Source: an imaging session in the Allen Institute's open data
# Inhibitory neurons in visual cortex change partners when a mouse stops working

For half an hour a mouse watched stripes and licked when they turned. Throughout that time, most of the 800 inhibitory neurons recorded in its primary visual cortex rose and fell together. Then the mouse largely quit, and the cells regrouped. Half of them surged for about 40 seconds every three to five minutes. About a sixth, which had been their partners earlier, now became most active in the lulls and dropped back at each surge.

Visual responses carried on almost undisturbed beneath this rearrangement. The cells answered a turn of the stripes as strongly when the mouse ignored it as when it was working. They also kept signalling the motionless screen in surprising detail, separating gratings of identical orientation for as long as 20 seconds.

## The circuit and the task

Cortical inhibition comes from several families of neurons. Parvalbumin cells act near the cell bodies of excitatory neurons, and somatostatin cells act on their dendrites. VIP cells mainly inhibit other inhibitory cells, while neurogliaform cells spread slow inhibition through the top layers. In this five-month-old female mouse, the calcium indicator jGCaMP8s was targeted to all inhibitory neurons, so the families were seen side by side but could not be told apart.

The cells lay in a column 400 µm wide, at eight depths from 49 to 324 µm, roughly from layer 1 to the bottom of layer 2/3. Each was sampled about 11 times a second for an hour. Activity is given as ΔF/F, the percentage by which fluorescence exceeds a cell's baseline, and differences are given in percentage points. That baseline follows slow trends, so some comparisons across the hour use one fixed at its working-period level.

The mouse, head-fixed on a running disc, was at an early stage of learning to detect change. In this protocol a stationary grating fills the screen and occasionally turns by a right angle, and a prompt lick earns water (Garrett and colleagues, 2020). Licking too early postpones the turn. There were four gratings, at 0°, 90°, 180° and 270°, and 258 changes.

In the first 30 minutes the mouse licked within a second of 52 of 80 changes (65%), typically after 0.43 s. It also guessed heavily, licking at about 40% of comparable moments without a change. After a patchy nine minutes it largely quit. In the last 21 minutes it answered 9 of 129 changes, and its licking fell from 67 to 7 licks a minute. Running, pupil size, eye position and water deliveries were not available, so every statement about them below is an inference.

## 1. The cells regroup when the mouse stops working

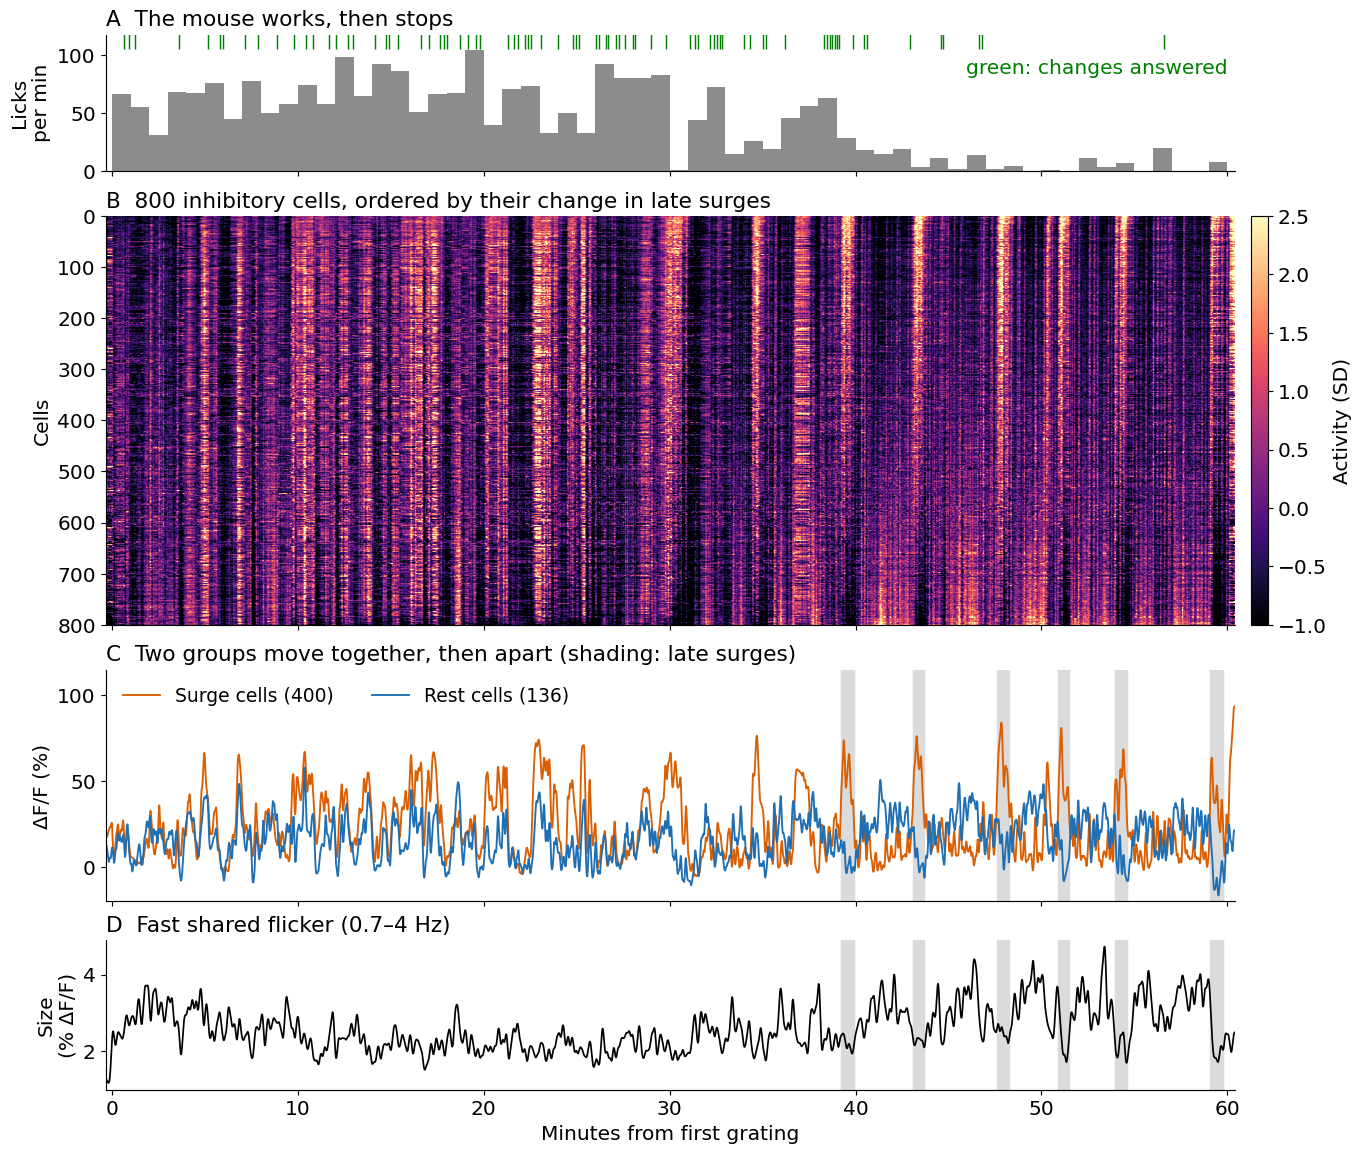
While the mouse worked, a single shared rise and fall accounted for 41% of the cells' second-to-second variation, and the next strongest pattern for only 7%. After it quit, the first pattern weakened to 33% and the second grew to 19%.

Six long surges stood out in this late period. Each lasted 34 to 41 s, and they began 183 to 307 s apart. They were not returns to the task, since the mouse answered only one of the 25 changes that fell within them.

Four hundred cells rose in all six surges, on average from 12% to 52% ΔF/F. Another 136 fell in all six, from 25% to 4%. I call them surge cells and rest cells, although they are loosely bounded ends of a continuum, and both occurred at every depth. Each cell kept its role: its change in three of the surges predicted its change in the other three with a correlation of 0.96.

The unexpected part is how these same groups behaved earlier. During work their slow activity was positively correlated, at 0.68. The link collapsed near minute 30, as the mouse first faltered, and in the last 21 minutes the correlation was −0.35. Groups chosen from the first three surges alone still showed the reversal in later, separate data (0.71 during work, −0.21 late).

The novelty lay in the lulls, because surge cells had often climbed just as high during work. Against a fixed baseline, rest cells averaged 17% during work, about 45% in the late lulls and 20% in the surges. A surge therefore returned them to their working level.

Other cells moved the opposite way. A largely different sixth barely followed the majority during work (0.19) but fell into step late (0.68). Across all pairs of cells, the average slow correlation slipped only from 0.33 to 0.26.

Over fractions of a second, surge and rest cells remained as tightly coupled late (0.75) as early (0.73). Between surges the whole population flickered together at 0.7 to 4 Hz, and rest cells followed this flicker about twice as closely as surge cells did (0.31 against 0.16). Every surge damped it, by 25 to 38%.

The tissue ended the hour within 1.5 µm of its starting depth. Stray light from the surrounding mesh of axons and dendrites, the neuropil, matters more. Without correction for it, 101 of the 136 rest cells still fell during surges, but the correlation between groups went from 0.73 to 0.06. The loss of partnership is therefore firmer than the exact negative value. Quitting cannot be separated from elapsed time, or from changes coming twice as often once licks no longer postponed them.

Other work suggests a mechanism. Bugeon and colleagues (2022) found that putative parvalbumin basket cells and some somatostatin cells are most active during resting, oscillating states and are locked to the oscillation. Most VIP cells and putative Martinotti somatostatin cells prefer running. The two sets differ in their receptors for acetylcholine.

My guess is that the surges were bouts of arousal or running that interrupted a drowsy state, and that many rest cells are basket cells. A common fast input would keep all the cells flickering together, while a slow modulator would push them apart. During work the modulator may have stayed high, leaving the common input in charge. One observation fits less well: the flicker was also strong in the first few minutes, when the mouse was licking busily.

## 2. A change brings a burst and then a dip, even when ignored

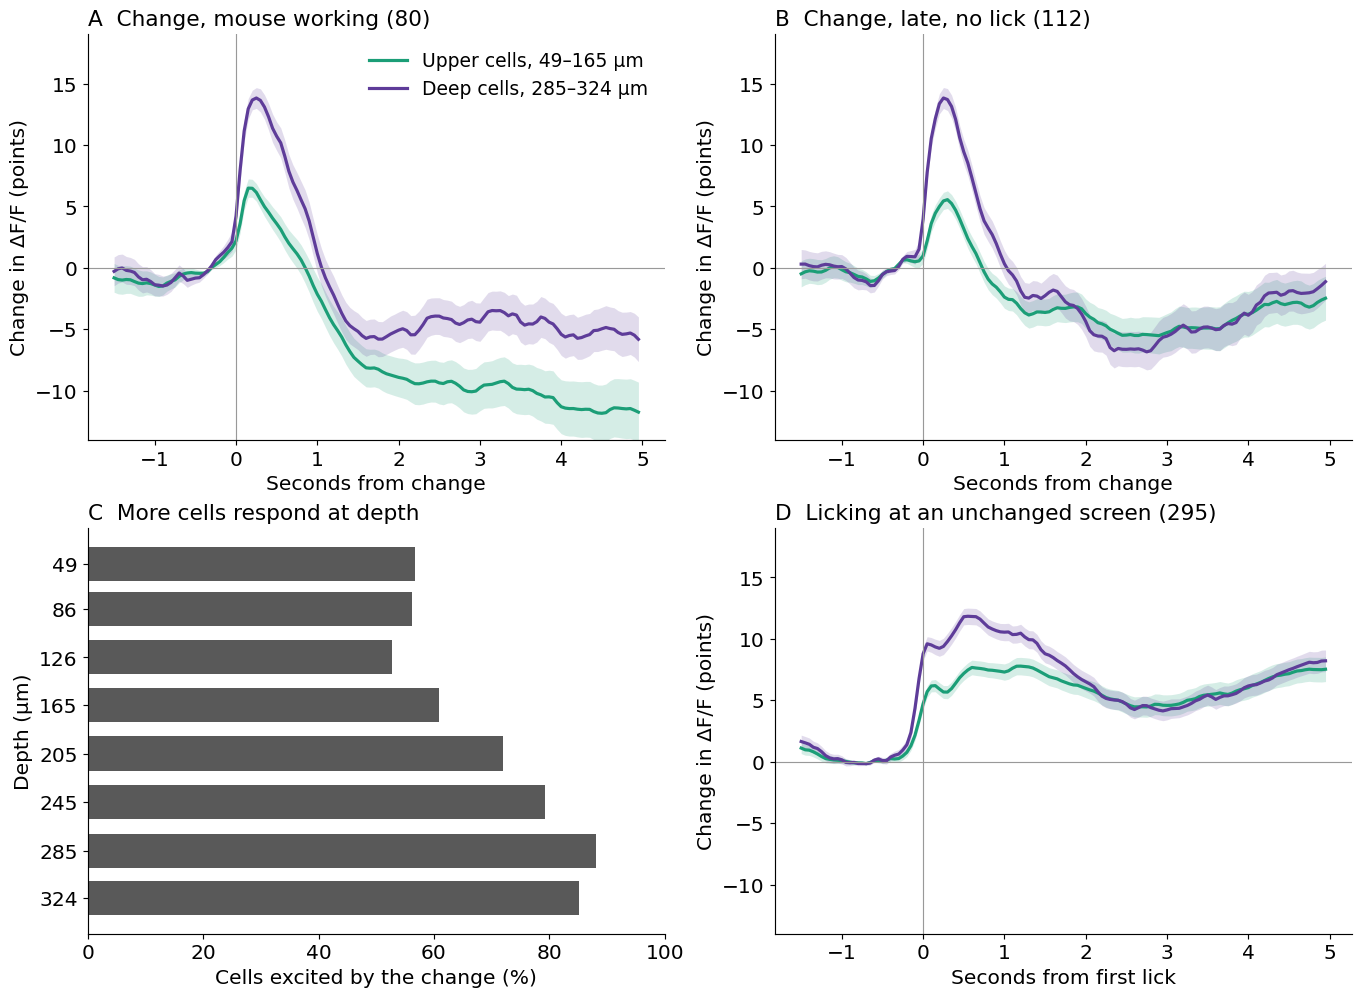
A turn of the grating excited 561 cells (70%) within about half a second and suppressed 34 (4%). The burst began within a tenth of a second, peaked near a quarter of a second and was over in about one second. The neuropil burst too, but 53% of cells remained excited when its light was subtracted in full.

Deep cells responded most. At 285 to 324 µm, 87% of cells were excited and the average rise was 12 points. At 49 to 165 µm, the figures were 57% and 5 points. The gradient held among the brightest cells, which are least affected by neuropil. The deep cells probably respond more because they lie nearer to layer 4, where visual input from the thalamus arrives.

Engagement made no detectable difference. The burst averaged 7.9 points during work and 7.4 points on 112 late changes that drew no lick. The same cells carried it in both periods (correlation 0.88), and it was similar inside and between surges. When this mouse stopped answering, the news of the change was still reaching its visual cortex.

A longer and opposite effect followed. Two to four seconds after a change, 357 cells (45%) were less active than before it, and only 77 were more active. During work the upper cells dropped by about 10 points from a starting level of 26%. On gratings that stayed long enough, they took about 15 s to recover.

Drinking cannot be the whole cause, because the population still dipped by 5 points after late changes with no lick. VIP cells are common in the upper layers and are known to be suppressed by high-contrast drifting gratings (Millman and colleagues, 2020). A fresh grating may recruit somatostatin cells that hold them down. Alternatively, the change may make the mouse pause its movements, withdrawing a source of excitation.

## 3. The cells rise as much with a lick as with a visual change

The mouse began 295 bouts of licking at a screen that had not changed for at least four seconds. At these bouts 656 cells (82%) were excited. The average rise, 7.9 points, matched the response to a right-angle turn of the entire screen (panel D above). It started 0.1 to 0.2 s before the tongue touched the spout.

Licking and visual change drew on overlapping cells. Deep cells again rose more than upper ones, by 10 points against 6. Cells that responded strongly to ignored changes tended to respond strongly to licks (correlation 0.46). Licking, however, brought no dip below baseline. Even a single isolated lick left the cells raised 1.5 s later, which is hard to explain by a brief jolt of the brain. The plateau beyond two seconds is not specific to licking: bouts began at a low ebb, and activity climbed as far from similar lows without a lick.

The early onset points to a signal that accompanies the start of a movement. A visual route is also possible. If the eyes move when the mouse licks, stationary stripes sweep across the retina. Mouse visual cortex is known to receive both this visual consequence of an eye movement and a separate, non-visual signal from the thalamus (Miura and Scanziani, 2022). This session cannot separate the two routes.

## 4. The cells tell apart gratings of the same orientation

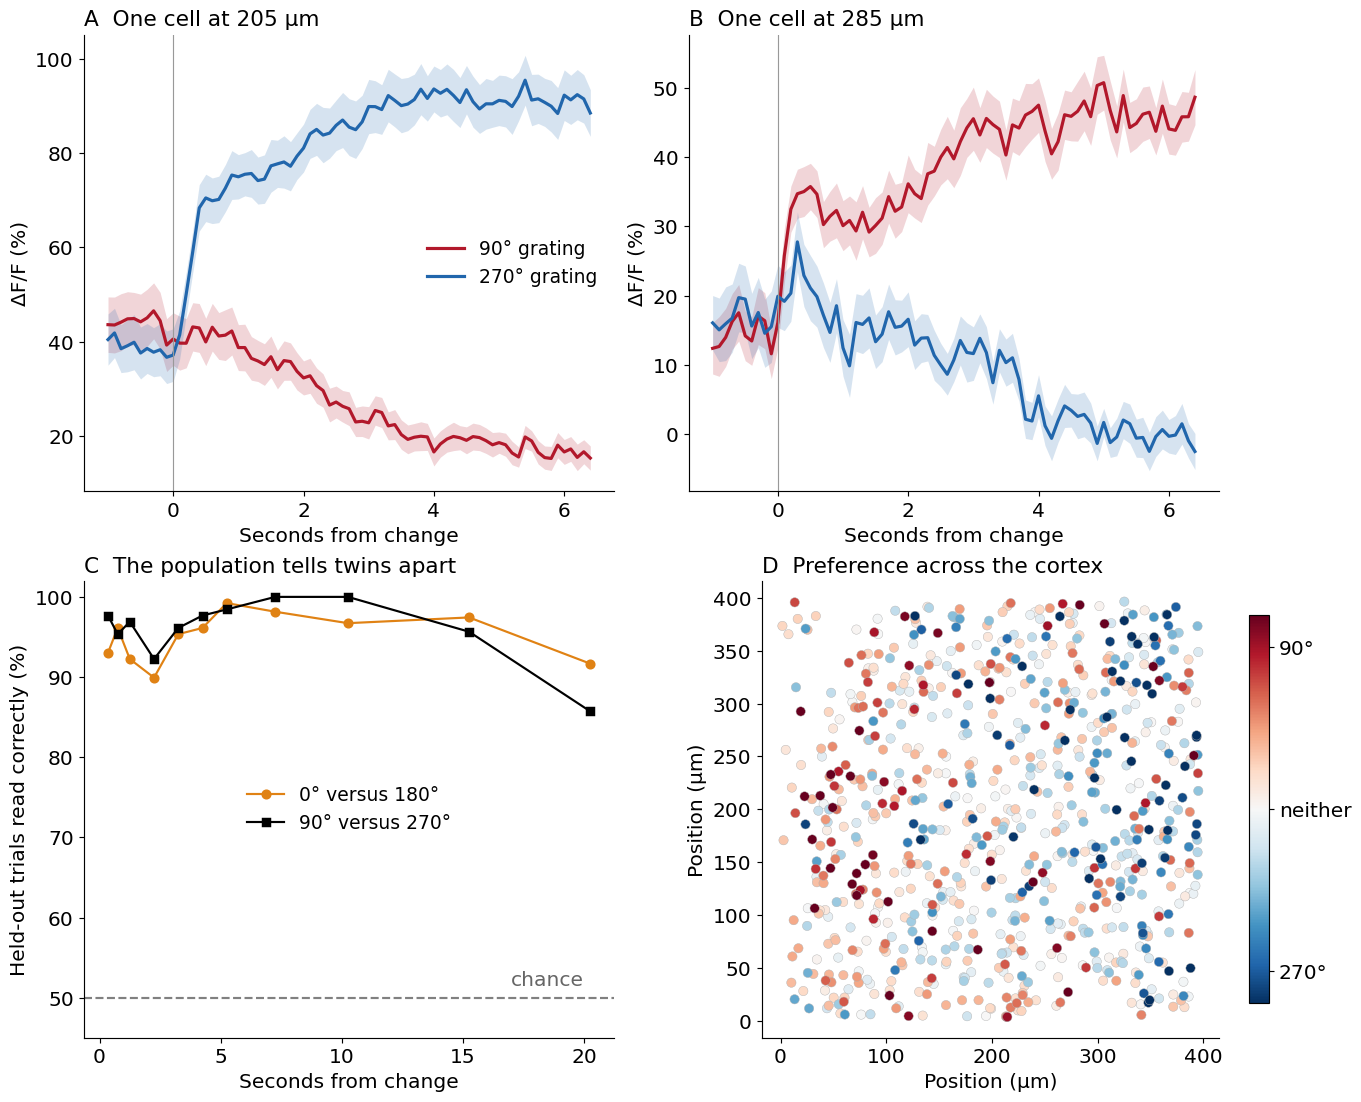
The four gratings form two pairs of twins. A stationary grating turned through 180° keeps its orientation, and should differ only in where its light and dark bars fall. The task never asks the mouse to distinguish twins. Inhibitory neurons, which are generally broadly tuned, might be expected to ignore the difference too.

They did not. Two to seven seconds after a change, 158 cells (20%) distinguished 0° from 180°, and 386 (48%) distinguished 90° from 270°, four in five of them favouring 270°. For comparison, 251 (31%) distinguished the two orientations. In 107 cells the gap between twins exceeded the trial-to-trial standard deviation, which never happened when the labels were shuffled. These strongly selective cells made up 7% of the upper cells, 24% of those at 245 to 285 µm and 15% of the deepest. Panels A and B show two of the clearest.

The distinction grew after the burst had passed, mainly in the strongly selective cells. At six seconds they typically differed between twins by about 20 points, against only 5 or 6 for the median cell. Slow accumulation of calcium may contribute to this growth, but the signal clearly did not adapt away.

Half a second of population activity identified the twin on 90 to 100% of held-out trials throughout the first 15 s. At 20 s, with few trials left, it still did so on 86 to 92%. Just before the change it performed at chance. The code also survived the regrouping, since patterns from the working period identified which of the four gratings was showing on 91% of late trials. Neuropil is an unlikely source, because in strongly selective cells the difference was four to ten times larger in the cell body than around it.

Preference had a rough geography. Once the population's shared rise and fall was set aside, cells on one side of the column leaned toward 90° and those on the other toward 270° (panel D). A cell's preference could be weakly predicted from cells above and below it, measured on different trials (correlation 0.26, p = 0.003). For the other pair the map was fainter (0.11).

The likely explanation is the map of visual space. Bars in this protocol are about 12° wide, so neighbouring cells often look at the same bar. An inhibitory cell that pools local input would inherit whether its patch of the screen is light or dark. Receptive fields were not measured, so this remains a hypothesis, and it requires a gaze that was steady relative to the width of a bar.

## 5. Missed changes tend to follow high inhibitory activity

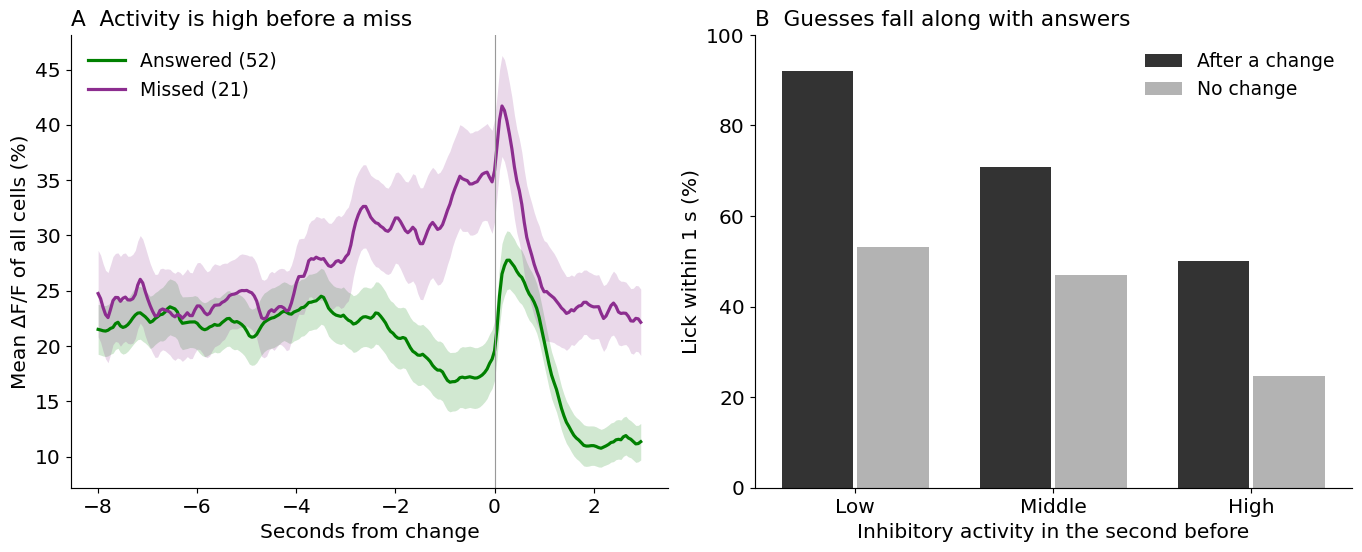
During the working period, the population averaged 17% ΔF/F in the second before an answered change and 35% before a missed one (p = 0.001). This comparison leaves out seven changes on which a lick came too early to be a response. The mouse answered 23 of the 25 changes that arrived when activity was lowest, and 12 of the 24 that arrived when it was highest.

The gap opened only in the last three or four seconds. It remained after allowing for the time since the last lick, the time in the session and the grating on the screen. It appeared again in the following nine minutes of patchy work, at 7% against 21%. The neuropil predicted misses at least as well, so the signal is widespread.

It is tempting to conclude that inhibition hid the change. Artificially driving parvalbumin or somatostatin cells does impair visual detection (Cone and colleagues, 2019). Here the early burst was somewhat smaller on misses, 5.5 points against 8.9, although answers also carry the rise that accompanies a lick. But guesses fell along with correct answers. With no change on the screen, the chance of a lick in the next second dropped from 53% at low activity to 25% at high activity.

The cells therefore seem to report a state in which the mouse is less ready to lick, perhaps because it is running or otherwise occupied. That state is unlikely to explain why it quit. Against a fixed baseline, activity before changes was only a little higher late (27%) than during work (23%).

## 6. Neighbours are only a little more alike than distant cells

Shared activity spanned the whole column. Cells at the same depth and 15 to 50 µm apart had an average correlation of 0.34. Cells more than 300 µm apart still reached 0.27. Among cells nearly above one another, the correlation fell from 0.33 at the same depth to 0.24 at a vertical separation of more than 220 µm.

Position thus made a modest difference, far smaller than the contrast between intermingled surge and rest cells. This is what would be expected if widely branching inputs reach the whole column and each cell's type determines how it responds. Local wiring would then add a weaker spatial layer, such as the map of twin preference.

## 7. Without a grating, most cells are more active

The screen carried no grating for only 20 seconds at each end of the session, so these observations are tentative. Against a fixed baseline, mean activity was 54% ΔF/F in the opening blank and 61% in the closing one, compared with 24% under gratings. It fell within about two seconds of the first grating's arrival.

Largely the same cells were raised in both blanks, an hour apart (correlation 0.69), and they tended to be those least excited by changes (−0.46 and −0.52). That fits a release of cells that gratings normally suppress, although arousal could have contributed at both ends.

In the opening blank the cells were also unusually independent. Their fast fluctuations had an average pairwise correlation of 0.04, against 0.17 with gratings and 0.11 in the closing blank. The pattern of which cells fluctuated together partly carried over. Its similarity to the pattern under gratings was 0.26 in the opening blank and 0.46 in the closing one, compared with about 0.60 for equally short stretches of grating. Some of the coordination may therefore be built into the circuit, and some supplied by the stripes each time the eye shifts across them.

## What this session suggests

In this one mouse, the same inhibitory cells carried a stable account of the screen and a changeable account of the animal. The burst at each change and the lasting signature of each grating survived the mouse's quitting. The slow partnerships among the cells were partly redrawn. Average activity rose only a little, yet different cells were supplying it at different times. If surge and rest cells belong to the families that other work suggests, quitting the task shifts where inhibition lands on excitatory neurons more than how much of it there is. Testing that would require the cells' molecular identities, together with a record of running and pupil size.

